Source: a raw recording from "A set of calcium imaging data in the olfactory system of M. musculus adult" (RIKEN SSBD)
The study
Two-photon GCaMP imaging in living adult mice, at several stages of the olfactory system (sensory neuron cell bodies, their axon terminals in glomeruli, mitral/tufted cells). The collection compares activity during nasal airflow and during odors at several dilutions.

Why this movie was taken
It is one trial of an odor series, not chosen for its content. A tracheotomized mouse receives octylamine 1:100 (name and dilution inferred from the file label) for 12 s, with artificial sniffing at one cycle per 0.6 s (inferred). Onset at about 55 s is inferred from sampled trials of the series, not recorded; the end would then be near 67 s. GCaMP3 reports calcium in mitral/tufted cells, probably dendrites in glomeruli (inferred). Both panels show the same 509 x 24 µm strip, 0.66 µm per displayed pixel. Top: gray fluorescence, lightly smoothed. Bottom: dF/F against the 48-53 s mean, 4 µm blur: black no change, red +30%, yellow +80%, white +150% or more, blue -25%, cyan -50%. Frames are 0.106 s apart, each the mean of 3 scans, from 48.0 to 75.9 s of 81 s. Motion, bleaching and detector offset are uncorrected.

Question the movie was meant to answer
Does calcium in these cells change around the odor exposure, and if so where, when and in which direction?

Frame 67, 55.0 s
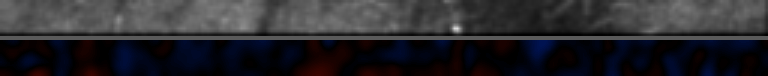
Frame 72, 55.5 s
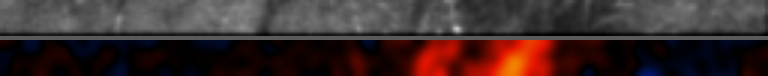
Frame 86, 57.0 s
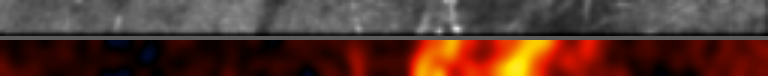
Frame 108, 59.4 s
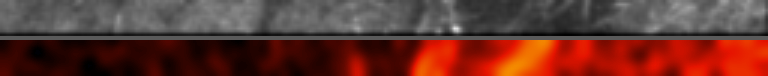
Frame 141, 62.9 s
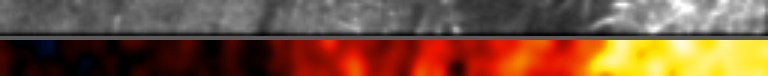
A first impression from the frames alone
Under the same odor pulse, neighbouring regions show a step that weakens and a multi-second ramp. Seen: the first group jumps to about 30-65% within about 0.2 s at 55.4-55.5 s and weakens from about 57.5 s. The late group creeps from 56.5 s, steepens after 58.2 s and levels off only near 62.2-62.9 s. The ramp spans about seven inferred sniffs, far slower than GCaMP3 onset. Inference: lower receptor sensitivity, slow release from inhibition, regenerative local excitation, or a larger share of mitral than tufted dendrites. The steepening looks more like a threshold or positive feedback than simple exponential filling. The notes give a longer delay with file number over four trials (1.8 to 3.7 s), which would suit adaptation if that is recording order.

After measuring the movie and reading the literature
Neighbouring smell-map patches: instant step versus slow, delayed ramp
In four of four recordings from one spot in one mouse's smell centre, one patch responded to an odor almost at once and then faded, while a neighbouring patch took seconds to climb to a stronger response that began later in each higher-numbered file; why it was delayed was not tested.

What cannot be tested comes first. Odor at the nose, trial order, axon terminals, rest interval and inhibition were not measured, so the cause is open. The imaged field also drifts between trials in the same order as the main new effect: baseline images of the late region correlate only 0.38 between files 16 and 20.

What is seen is solid within each trial. In 4 of 4 trials one region jumps at the inferred odor onset with a rise constant of about a quarter of a second, peaks about 1.2-1.9 s later and fades. Beside it, a late region barely moves for about two seconds or more, accelerates, and reaches a larger relative change over several further seconds. The same indicator reports both, so GCaMP3 kinetics cannot explain the ramp. Averaging three scans spans 0.106 s, far too short to make it. The excerpt starts and ends without cutting the rise. Spatial averaging is not the cause at the scale tested: all 30 small sites per trial rise about as gradually as the whole region.

The rise is better described as a sigmoid than as exponential filling in 4 of 4 trials. From file 16 to file 20 its midpoint moves later by 1.76-2.06 s while its steepness changes by a factor of 0.90-1.12; stretching would need 1.46. Between files 18 and 19 stretching is not excluded, and amplitude falls in file 20. A third, weaker region slides in the same order, with the last step within error. The first region's onset does not follow the trend.

I favour slowly accumulating drive crossing a steep threshold in less sensitive glomeruli, possibly delayed by adaptation. This is inference. A regenerative process within the glomerulus is not excluded. Release from inhibition by the imaged first region is unlikely, because its fade is not slower when the late region is later. The late region's small sniff-rate rhythm hardly grows while fluorescence doubles, so the odor response is mostly tonic.

Slow beside adapting responses are known: PMC8059884 reports slowly rising glutamate input in less responsive glomeruli at higher concentration while the most sensitive adapts. PMC4585128 attributes minutes-long habituation to sensory neurons. The contrast is thus a new case of a known kind. What I did not find in print is the sliding of a nearly fixed ramp, and that rests on four trials of one field with drift as a confound. The source paper could not be opened and may show it.

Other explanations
1. Regenerative local excitation in the late glomerulus (about 20%). For: fixed steepness with variable delay. Against: a second region slides similarly; PMC8578712 found only modest effects of blocking multisynaptic excitation on slow glutamate dynamics. A fixed upstream threshold can look the same.

2. Release from inhibition by the imaged first group (about 8%). Against: later late-group onset is not accompanied by a slower first-group fade; time constants 2.7, 2.4, 1.9, 1.7 s, with 95% ranges 2.1-3.9, 1.9-3.0, 1.5-3.0, 1.3-2.3 s. The ranges overlap, so a faster fade is not established either. Unseen inhibitory cells are not excluded.

3. Late group suppressing the first (about 3%). Against: the first is already fading in files 19 and 20 while the late group is at only 3-6% (57.1-58.3 s).

4. Different mitral/tufted share (about 10%). It could shape the ramp. Latencies read in PMC6597857 are hundreds of ms. A focus drift that changes the sampled dendrites could alter delay between trials.

5. Field drift as the cause of the sliding, not of the ramp (about 15% for the sliding). For: same order as the delay. Against: sites within a trial differ in midpoint by only 0.08-0.13 s SD, far below 1.9 s, and the measured in-plane drift is about 3 um. Axial drift is unknown.

6. Optical or display artefact producing the within-trial ramp (about 3%). Against: gray panel, small lateral shifts, no duplicate frames, almost no clipping. GCaMP3 kinetics: same indicator rises with 0.23-0.26 s in the first group.

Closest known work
PMC8059884 (opened, selected passages): nearest. Same: slowly rising beside adapting responses under one odor, slow rises recruited in less responsive glomeruli at higher concentration, tonic signals without sniff coupling, matching glutamate and calcium dynamics. Differs: 2-4 s presentations in the passages read; no fixed-shape ramp sliding by seconds between repeats seen there. What is left as new is only that sliding, in 4 trials of one field.

PMC8578712 (opened, passages): direct sensory input provides most drive; blocking multisynaptic excitation reduces adaptation or enhances tonic rises.

PMC4585128 (opened, passages): 30 s odor exposure lowers glomerular responses for minutes, attributed to sensory neurons; amplitude, not delay.

PMC6597857 (opened, passages): inhalation-linked cell-type latencies of hundreds of ms.

PMC3610170 and PMC6826284, opened, passages: nothing matching seen.

PMC9352350, PMC6397951, PMC3240484: search openings only.

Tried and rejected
Exponential, two-stage and Gompertz rises fitted worse than a logistic in 4 of 4 trials; the Hill build-up fit was degenerate, so a concentration threshold is not excluded. Sum of sharp local steps: rejected at 8 x 7 um, not for finer scales or single dendrites. Reciprocal inhibition: no matching change in first-group fade. Travelling wave: half-times over x 640-760 differ by about 0.2 s in each of 4 trials, with the edge strip x 600-640 later by 0.1-0.7 s, so no clear wave. My first draft gave the delay order without checking the field: that check found drift in the same order and lowered the novel case.

